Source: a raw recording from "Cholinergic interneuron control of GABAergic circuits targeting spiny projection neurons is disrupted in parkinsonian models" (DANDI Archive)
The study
The authors ask how striatal cholinergic interneurons, which release acetylcholine, act on GABAergic interneurons that regulate spiny projection neurons, and compare healthy mice with Parkinson's disease models.

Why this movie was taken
It is one of many repeated trials imaging extracellular acetylcholine around electrical stimulation in control and model mice; it was not chosen for what it shows. This is a control male C57BL/6 mouse (mouse 3, slice 2, field 2, trial 3), in a live 280 µm sagittal brain slice. Two-photon imaging (920 nm) of GRAB-ACh3.0, a membrane sensor that brightens on binding acetylcholine. Left: fluorescence, fixed contrast. Right: change from the 3 s before the pulse, -20% (black) to +150% (white), more heavily smoothed. The field is a disc 50 µm across, 0.13 µm per displayed pixel; corners and central dot are unscanned, and fine flicker is photon noise. 182 frames, about 51 ms apart, 0 to 9.299 s. One pulse is logged at 4.95 s, from a bipolar electrode outside the field. Frames are smoothed over three time points, so sharp onsets blur slightly; motion and bleaching are uncorrected. No cell or structure is labelled.

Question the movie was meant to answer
Does the sensor signal in this field change around the pulse, and if so when, where, by how much and for how long?

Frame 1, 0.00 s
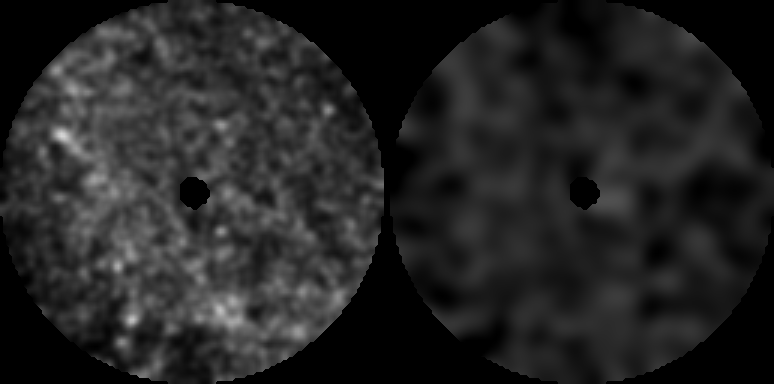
The field is striatal neuropil, a mesh of fine dendrites, axons and probably glial processes whose membranes carry GRAB-ACh3.0, so its brightness reports acetylcholine in the extracellular space beside them. Cholinergic interneurons are only about 1-2% of striatal cells, but their dense, highly branched axons supply most of the acetylcholine [PMC4204445]. Many fire spontaneously even in slices, and acetylcholinesterase quickly breaks down what they release, so a low, fluctuating tone is expected. The transmitter acts on nicotinic receptors on several GABAergic interneurons and dopamine axons, and on muscarinic receptors, including M2/M4 autoreceptors that curb further release. The pulse at 4.95 s should excite cholinergic axons directly and perhaps recruit interneurons through other inputs; this trial asks how much acetylcholine reaches this patch, and how long it stays.

For now the tissue is unstimulated. The sensor-bearing membranes give a dim, granular signal, stronger in a few small spots and patches and weak near one edge, where an unlabelled soma or vessel may lie. That pattern mixes sensor density with bound acetylcholine, so it cannot map release sites. The change map stays near zero, with shallow mottling attributable to photon noise, so no release event stands out above resting tone.

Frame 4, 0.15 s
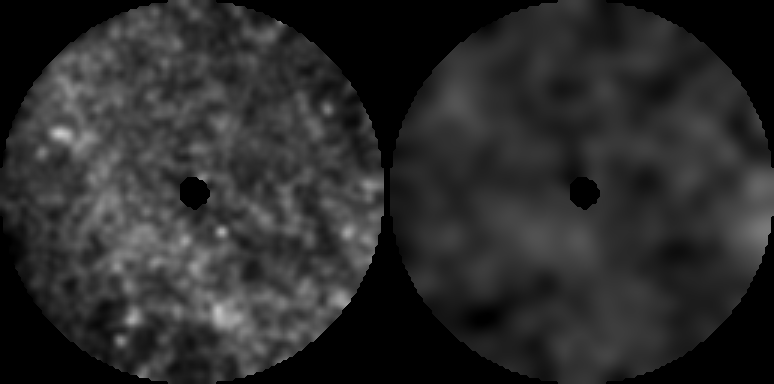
The cholinergic axons have probably begun a small spontaneous release, nearly 5 s before the pulse, so the electrode cannot be its cause. GRAB-ACh signal averaged over the field climbs from about 1% at 0.00 s to 5% at 0.10 s and 10% at 0.15 s, in the centre and at the rim alike. It is uneven: a patch several micrometres across at one margin reaches about 50% above baseline, with weaker lifts below the centre and in a second patch on the opposite side. The bright sensor-bearing structures have not moved, so tissue movement is an unlikely cause.

The likely source is one or a few cholinergic interneurons firing on their own, with release strongest at varicosities near that margin, some possibly just outside the scanned disc. Acetylcholine would then spread a few micrometres before cholinesterase removes it. A start-of-scan effect is the main alternative, but in other control trials the signal begins at its highest and slides down without such a climb. Release should decay over the next few frames.

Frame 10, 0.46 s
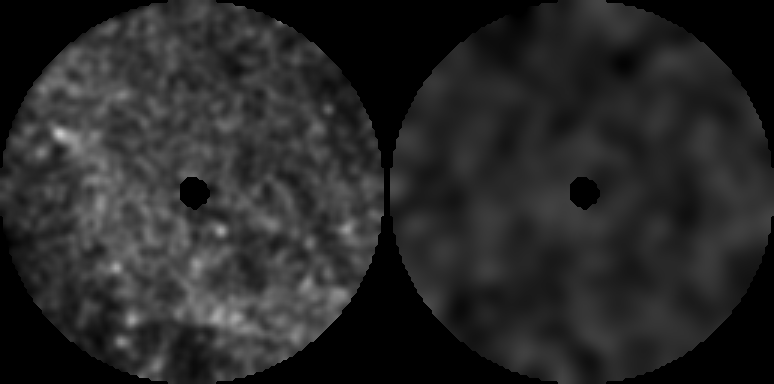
The neuropil has a small acetylcholine transient that involves most of the patch, and by 0.46 s it has largely cleared. GRAB-ACh signal averaged over the field peaks at about 13% above baseline at 0.21-0.26 s, with some nine-tenths of the disc raised, then falls to 10% at 0.31 s and 6% at 0.46 s. The margin patch leads in size, at roughly 55-65% at 0.21 s, and drops to about 28% by 0.31 s and 12% by 0.41 s. The field does not return fully to zero, but settles about 5% up.

The breadth and the smooth rise and fall over about 0.3 s are not what photon noise gives, and the bright sensor-bearing structures hold still. This supports spontaneous firing that reaches many varicosities, more densely or more strongly near one margin. The fall has a time constant near 0.12 s, which suggests that cholinesterase clears this small release quickly and that the sensor can follow at about that pace. A scan-onset effect cannot be wholly excluded, but would not readily explain the local hot patch.

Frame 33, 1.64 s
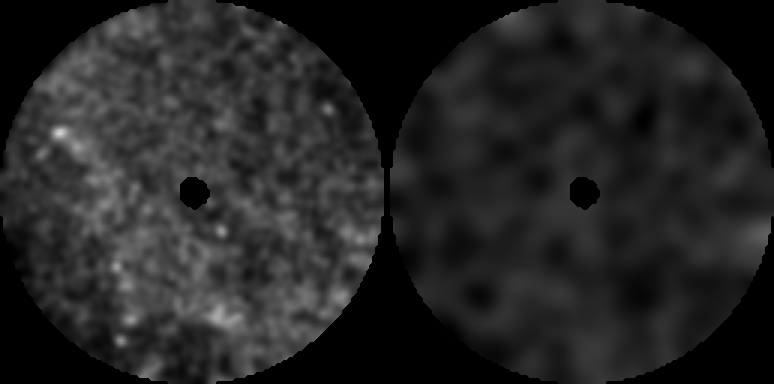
The neuropil continues to show small local acetylcholine rises, on a field level that drifts down toward rest. GRAB-ACh signal averages about 5% above baseline until 0.9 s and about 2% by 1.1-1.3 s. The margin patch that led the first transient lifts again to about 33% at 0.77-0.87 s, and again to about 30% between 1.44 and 1.64 s. At 1.44-1.54 s the whole field also rises, to about 5.5%, together with a second patch, on the opposite side, that had also risen at 0.15-0.26 s.

Returns to the same two places argue against noise, which should fall anywhere. They fit small groups of varicosities, perhaps on the same axons, releasing when a cholinergic interneuron fires. In other striatal slices these cells pace at a few spikes per second, and most of that activity would probably still be too small to see here.

Absolute tone cannot be read without a calibration. The brightest sensor-bearing structures hold their positions, so drift does not explain the lifts; the slow fall of the average is probably partly bleaching.

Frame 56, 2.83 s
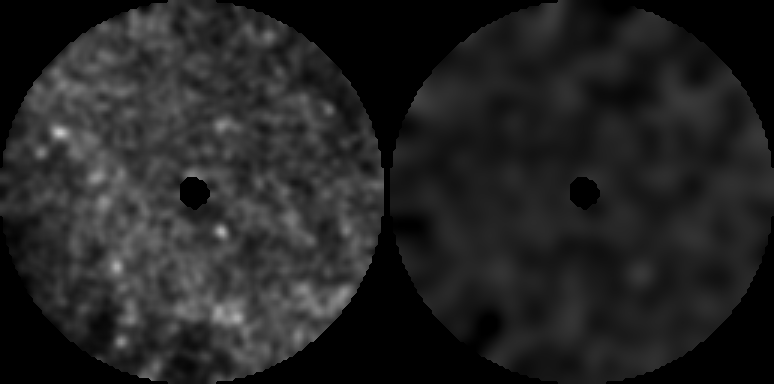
The neuropil settles to its resting acetylcholine level by about 1.8 s and holds it through 2.83 s, with no local release or field-wide rise that stands clear of the flicker. The margin lift seen at 1.64 s has gone by 1.80-1.85 s and does not reach its earlier size again, so the small releases of the first 1.7 s have paused or fallen below what this patch can show. The deepest dips fall mostly in the dim tissue near the edge, where few photons make the ratio unstable, so they are not evidence of falling acetylcholine.

This steadiness suggests that release and cholinesterase breakdown are roughly balanced here, or that tone is too low to detect; the sensor cannot tell these apart without a calibration. From 1.95 s the frames also belong to the baseline itself, so an average near zero is partly built in. The absence of a local, lasting rise is more informative. The brightest sensor-bearing structures keep their places, so a response to the pulse should be readable against stable tissue.

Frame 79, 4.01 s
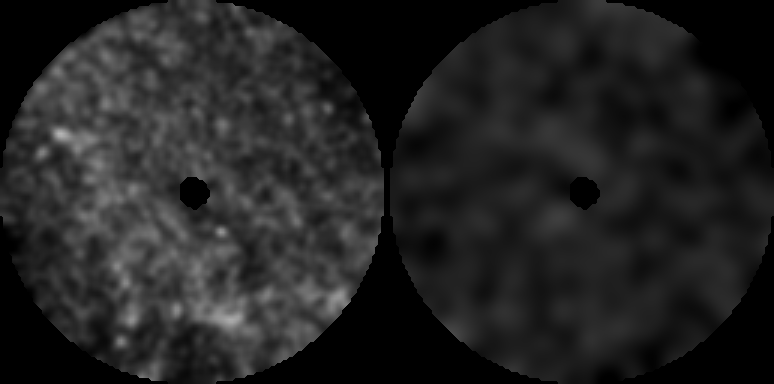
The neuropil shows no visible change in acetylcholine between 2.83 and 4.01 s, about a second before the pulse. Small lifts in GRAB-ACh signal, mostly no more than about 20-30% above baseline, turn up in a new place each time and do not grow or spread. The sensor's slow unbinding should let even a brief release linger across several frames, so these look like photon noise rather than varicosities releasing. The dip at one dim margin at 4.01 s likewise probably reflects few photons, not falling acetylcholine.

The sensor-bearing structures keep their places and much the same brightness, so neither drift nor bleaching is obvious here. Cholinergic axons may still be firing at a low, unsynchronised rate, with cholinesterase keeping each release below what this patch can reveal. If the pulse makes many of these axons fire together, their release should add up into a broad rise that outlasts this flicker.

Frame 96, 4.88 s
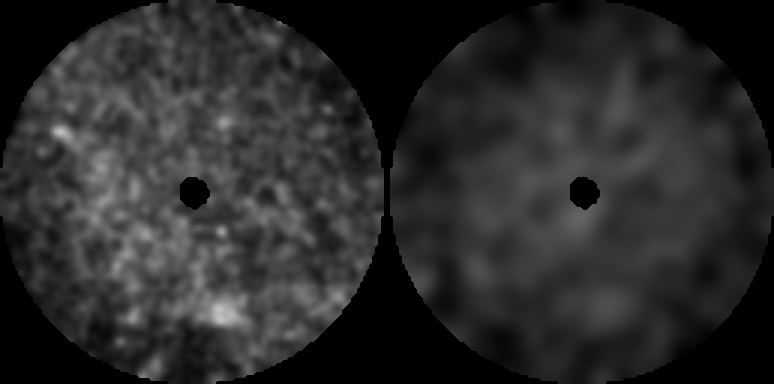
The cholinergic axons have probably just begun their response to the pulse. Through 4.73 s GRAB-ACh signal stays within its usual flicker, but by 4.88 s it lifts together across most of the central neuropil, to roughly 20-30% above baseline and nearer 40% in places. Earlier flickers were patchy; this breadth suggests release from many varicosities at once, as expected if the stimulus makes cholinergic axons fire together.

The label precedes the logged pulse by 0.07 s, but three-point smoothing mixes in the next frame, which starts near 4.93 s and probably spans the pulse. The lift therefore need not mean that acetylcholine rose early, and it understates the true size.

The rim stays near baseline. If the disc is scanned in a spiral from the edge inward, the centre would simply be sampled later, so this is not evidence of release starting centrally. The main bright structures hold their positions, which argues against a large movement, though a slight focus shift remains possible. A real release should now reach the rim and persist.

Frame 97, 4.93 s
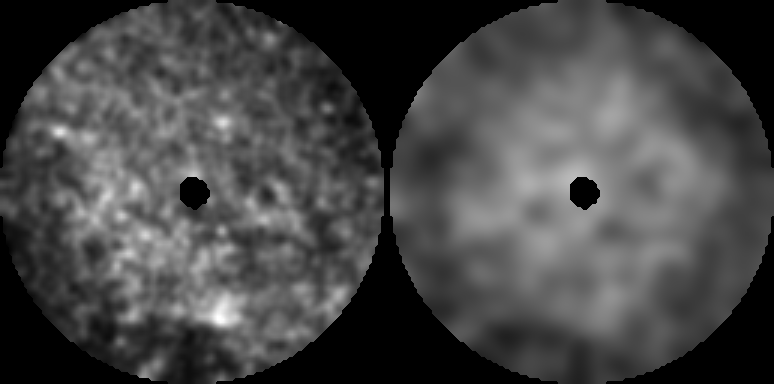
The cholinergic axons have now released acetylcholine across the whole patch, confirming the response suspected at 4.88 s. In one 51 ms step, GRAB-ACh signal climbs from about 20% to roughly 65-75% above baseline through the central neuropil, near 100% in places beside the centre, and the rim joins at about 25%. The raw fluorescence brightens too, and bright structures stay in place, so a focus shift is unlikely.

So fast and broad a rise fits spikes invading many local varicosities almost together, rather than transmitter diffusing in from the electrode past cholinesterase. The weaker rim fits an inward scan: the three-point average there would hold one post-pulse sample, against two centrally. If so, the rim should catch up next.

A few spots 2-3 µm wide and the tissue near the lower edge rise less. The spots lie on membrane of ordinary or above-average resting brightness, so lack of sensor does not explain them; fluorescence that cannot respond, such as sensor held inside cells, or less acetylcholine there could, though noise may produce the smaller ones. The averaging still understates the peak.

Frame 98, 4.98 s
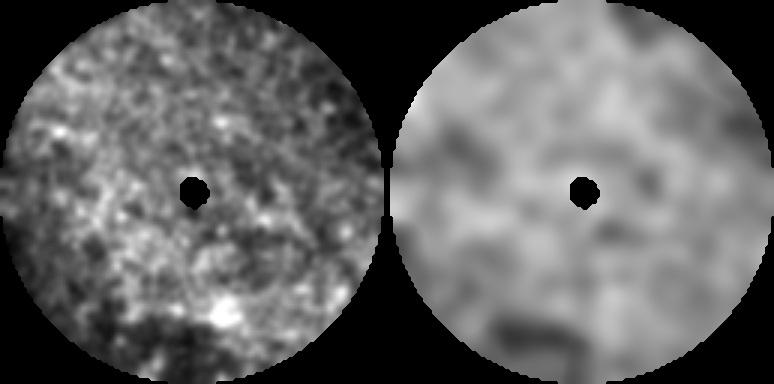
Acetylcholine now bathes almost the whole patch, with the rim catching up as predicted. GRAB-ACh signal there climbs from about 25% to roughly 70% above baseline, while the centre gains less, reaching about 90%. That supports scan order, rather than central release, as the reason the rim lagged.

The centre's climb over three frames, roughly 20, 70 and 90%, is close to what averaging a single abrupt step would give. Cholinergic varicosities therefore probably released most of their transmitter in one synchronous burst, filling the sensor within about a frame. Cholinesterase may already be clearing free acetylcholine, but slow unbinding would hide this, and no decline is visible.

The response stays weakest in a region several micrometres wide near the lower edge, at about 20% in its core, and in a few small spots that also lagged at 4.93 s. Because the map is a ratio, thin sensor alone should not lower it; unresponsive fluorescence, as in or over a soma, or less acetylcholine is needed. Successive frames share samples, so the smaller spots may still be noise.

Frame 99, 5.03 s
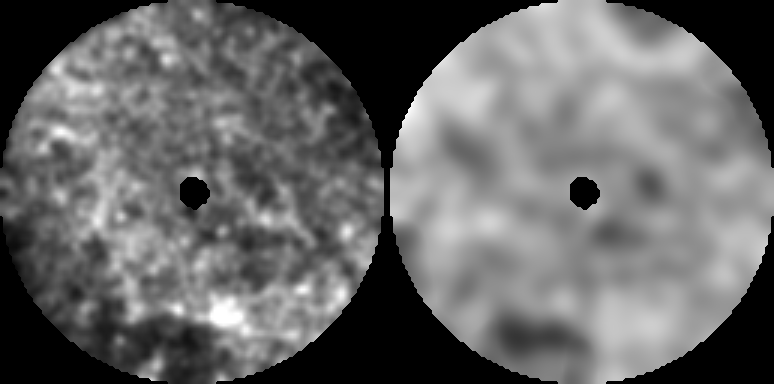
The acetylcholine transient is probably just past its peak, with clearance starting to overtake release. Around the centre, GRAB-ACh signal eases from roughly 90% to about 75% above baseline, while the rim edges up from about 70% to 85%. The inward-scan explanation still fits: the rim's average has only now filled with post-pulse samples, while the centre's has dropped its first, highest one. The loss is small, but its breadth makes it more convincing than local flicker.

Cholinesterase has probably removed much of the free acetylcholine already, and the measured decline should lag behind as the sensor slowly unbinds. There is no second rise to suggest a further large burst of release.

Two weak spots a few micrometres wide beside the centre stay in place and stand out more, at about 35-45%. One includes one of the brighter small resting structures, which suggests fluorescence that does not respond to acetylcholine rather than missing sensor, though the averaging still links these frames.

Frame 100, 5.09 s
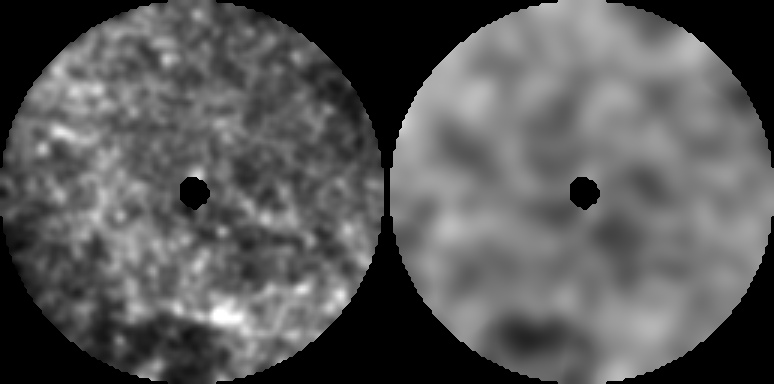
The neuropil is now clearly losing acetylcholine faster than its axons release it, which settles the suspected peak at about 5.0 s. GRAB-ACh signal falls almost everywhere in one frame, from roughly 75% to about 57% above baseline around the centre, and from 85% to about 70% at the rim. The raw fluorescence dims slightly while its bright structures keep their places, so movement is unlikely to explain the fall.

Losing about a fifth of the signal per frame would, if it continued, give a decay time near 0.2 s. Sensor unbinding probably sets part of this pace, but the small spontaneous rise at 0.2 s fell faster, near 0.12 s, so clearance or lingering release may also count here. In other striatal slices, a cholinesterase inhibitor roughly tripled the area of GRAB-ACh3.0 transients and slowed their decay [PMC13449880]. Nothing suggests a second burst.

The neuropil dims together rather than from one side, as expected for local breakdown everywhere; the rim's lead still fits its one-sample scan lag. The weak spots beside the centre persist, which makes noise less likely.

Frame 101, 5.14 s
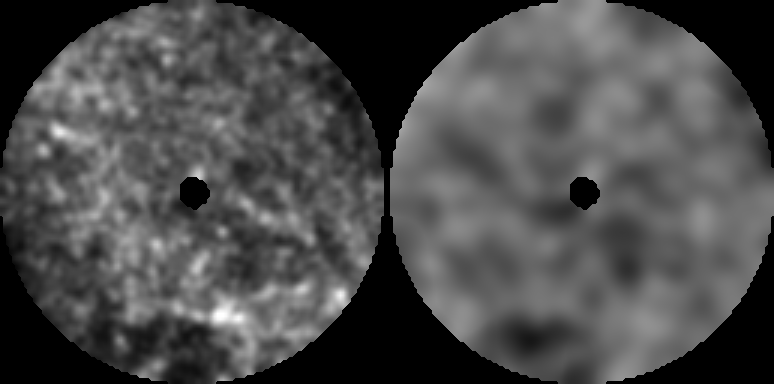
The neuropil keeps losing acetylcholine about 0.2 s after the pulse, with no sign of renewed release. GRAB-ACh signal slips from roughly 57% to about 43% above baseline around the centre, and from 70% to about 51% at the rim. The rim now sits near where the centre was one frame ago, again matching its scan lag.

Each region loses about a quarter of its remaining signal, slightly more than in the last step, so the fall is roughly proportional. That supports a decay time near 0.2 s and could come from sensor unbinding once free acetylcholine is low, although two steps cannot exclude slow residual release. Nicotinic receptors on nearby interneurons have probably seen a briefer pulse than this trace shows.

The weak region near the lower edge is already close to baseline in its core, and the elongated weak spots persist. A newly distinct one above the centre may be noise.

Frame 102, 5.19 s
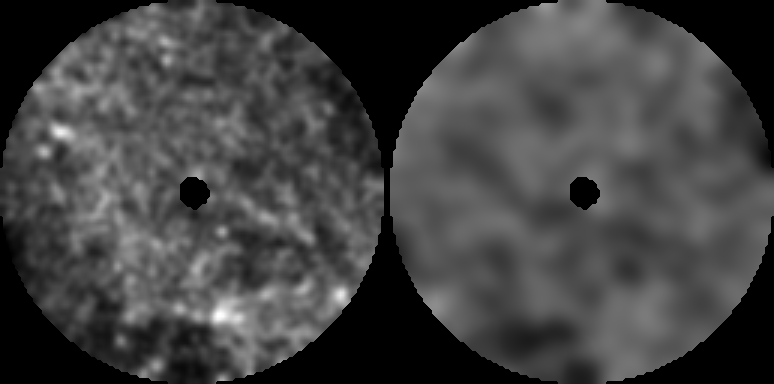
The neuropil continues to clear its acetylcholine about 0.24 s after the pulse, and the response is now at or below half its peak almost everywhere. GRAB-ACh signal averages about 38% above baseline, having fallen from roughly 43% around the centre and from about 51% at the rim, so the rim no longer leads. The field loses about a fifth to a quarter for a third time, which again fits a decay near 0.2 s. Sensor unbinding can explain much of this, with cholinesterase having probably cleared most free transmitter earlier; sustained release would be expected to slow the fall, though a weak residue could hide in it.

A weak band about 3 µm wide, running obliquely toward the centre, still holds its place at a little over half the field response. Its resting fluorescence is brighter than most of the field, so it is not simply a vessel or a gap in the sensor; unresponsive fluorescence inside a process or soma is more likely. The weak spot above the centre also remains, though its outline changes and shared samples could prolong noise. The near-baseline dips at the dim edges are probably unreliable for lack of photons.

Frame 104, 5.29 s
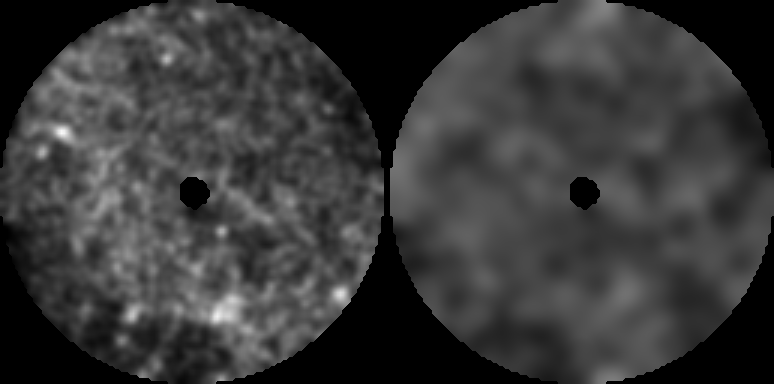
The neuropil keeps clearing its acetylcholine about 0.34 s after the pulse, leaving just under a third of the peak response. GRAB-ACh signal falls over two frames from about 38% to about 26% above baseline, evenly from centre to rim. The loss has eased to roughly a sixth of the remaining signal per frame, against a fifth to a quarter earlier, so the fall is slowing slightly, toward a time constant of 0.25-0.3 s. Slower sensor unbinding or clearance, or a little continuing release, could produce this; there is no second burst across the field.

Local differences are now comparable to the pre-pulse flicker; mainly the breadth of the lift marks it as response. The oblique weak band is less obvious as contrast fades, but still reaches only about half the field average, so it remains a stable feature. A thin sensor-bearing process beside the centre, probably a neurite, keeps its place, which argues against drift causing the decline.

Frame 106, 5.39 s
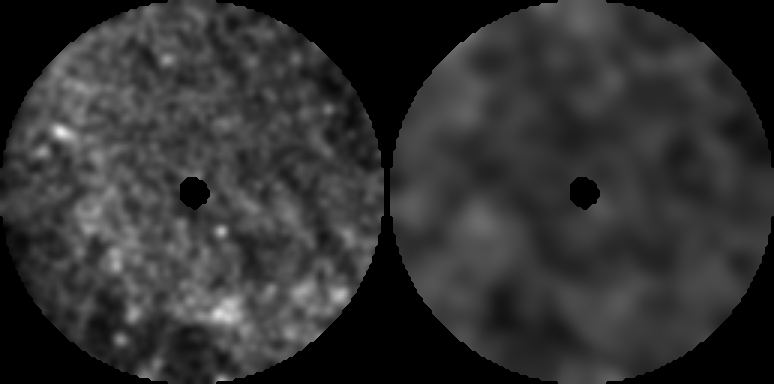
The neuropil is still returning toward its resting acetylcholine level about 0.44 s after the pulse. GRAB-ACh signal eases over two frames from about 26% to 17% above baseline, with about 14% around the centre and 19% at the rim. Each frame again loses about a sixth, slower than the first steps, so a weak, slow component is joining the decay. Sensor unbinding or slow clearance could supply it, and so could a residue of release.

What remains is uneven. Patches a few micrometres wide at the upper margin, below the centre and to one side reach about 40-55% in these frames, larger than any lift of that size in the quiet seconds before the pulse. They may mark places where release or clearance lasts longer, though the margin patch has few pixels behind it and should be read with caution.

The thin line beside the centre is fainter in single frames as the response fades, but it lies on a process that also shows in the resting tissue, so it is probably a real neurite. The bright sensor-bearing spots keep their places, so drift does not explain the decline.

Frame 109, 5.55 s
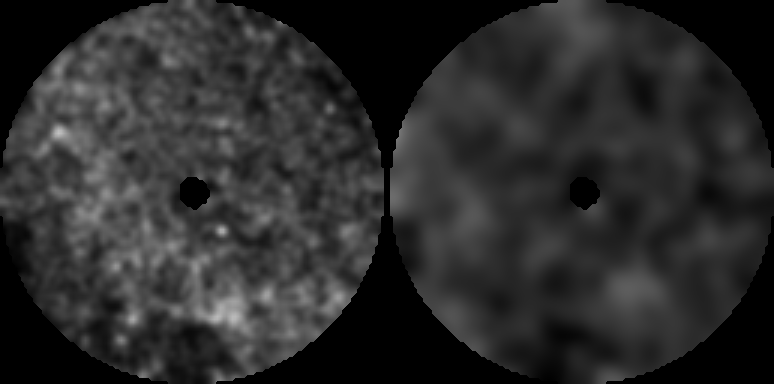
The neuropil has brought acetylcholine most of the way back to its resting level about 0.6 s after the pulse, with no second field-wide release. GRAB-ACh signal around the centre eases over three frames from roughly 14% to 8% above baseline, and the rim from about 19% to 11%. The last step loses under a tenth, so the decline is flattening above the level seen just before the pulse. One half of the field stays slightly higher, at about 12% against 9%.

A patch at the upper margin, which had fallen to about 23% by 5.34 s, lifts again to about 50% at 5.45-5.50 s before easing to about 33%. Another patch below the centre falls to about 20% at 5.45 s and returns to about 37% at 5.55 s. Both exceed the local flicker of the quiet pre-pulse seconds. They could be small local releases or slower local clearance; neither spreads, and the marginal one has few pixels, so I hold this loosely. Any pause or rebound in cholinergic firing would be hard to see here.

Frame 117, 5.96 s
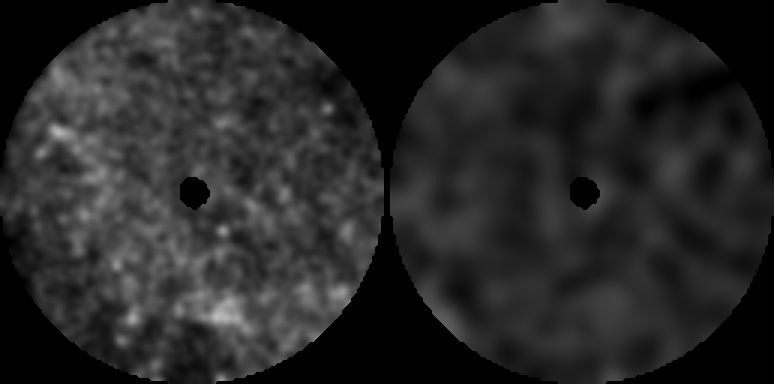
The neuropil is close to, but not yet at, its resting acetylcholine level about 1 s after the pulse. GRAB-ACh signal averages 10% above baseline at 5.55 s, levels off at about 6-7% between 5.70 and 5.91 s, and is about 5% at 5.96 s, whereas just before the pulse it was slightly below zero. The cholinergic axons therefore answered with one large burst followed by a weak tail that outlasts the main 0.2 s fall. The tail is somewhat stronger in one half of the field, and larger than in two comparison control trials, so it is not simply a fixed property of the sensor. Scattered release after the burst or slow local clearance could explain it; a slow unbinding component or a small focus change cannot be excluded.

The raised patch at the upper margin has faded by 5.75 s and is faintly back at 5.96 s, while the one below the centre weakens over the same period. Neither spreads. The oblique dip toward the dim upper edge at 5.96 s is absent one frame earlier, so it is not evidence of a cholinergic pause.

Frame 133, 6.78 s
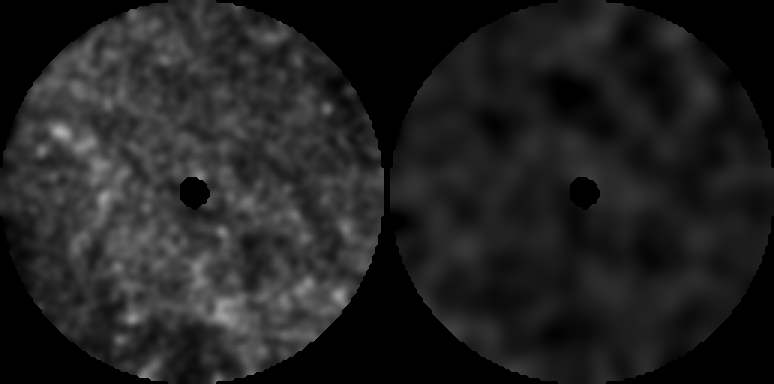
The neuropil finishes its return to the resting acetylcholine level between about 1 and 1.5 s after the pulse, with no late release. GRAB-ACh signal slides from about 5% at 5.96 s to 3% at 6.2 s and about zero at 6.4 s, so the weak tail of the response lasts roughly 1.4 s in all. By 6.5-6.8 s the average is one or two percent below baseline, and the small lifts and dips keep changing place.

That slightly low level is the one the field already had just before the pulse, and it lies on the slow downward drift present since the start. Gradual bleaching therefore explains it better than a pause in cholinergic firing or M2/M4 autoreceptors curbing release, both described in other striatal work. The bright sensor-bearing patch near the lower edge is a little fainter at 6.78 s, which fits the end of the response or flicker, and I would not call the low average an undershoot. A small or brief pause could still be hidden.

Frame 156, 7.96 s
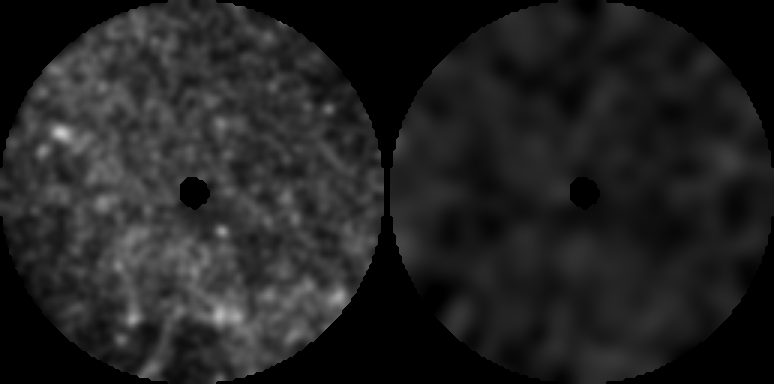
The neuropil holds its resting acetylcholine level from about 1.8 to 3 s after the pulse, with no late release. GRAB-ACh signal averages one to three percent below baseline, continuing the same slow downward drift, a little under 1% per second, that ran through the quiet seconds before the pulse. It shows no recovery of the kind expected after a cholinergic pause, so gradual bleaching is the simplest reading of the faint deficit.

The strongest local lift, about 2-3 µm wide and 30-40% above baseline beside the centre at 6.99 s, has gone by 7.19 s without spreading. A single varicosity releasing cannot be excluded, but a lift this small and isolated is also within what noise gives across many frames and places.

The bright sensor-bearing spots keep their places, and those near the lower edge are no longer fainter, so their earlier dimming was probably flicker too. Cholinergic axons may have resumed low, unsynchronised firing, which this patch could not reveal.

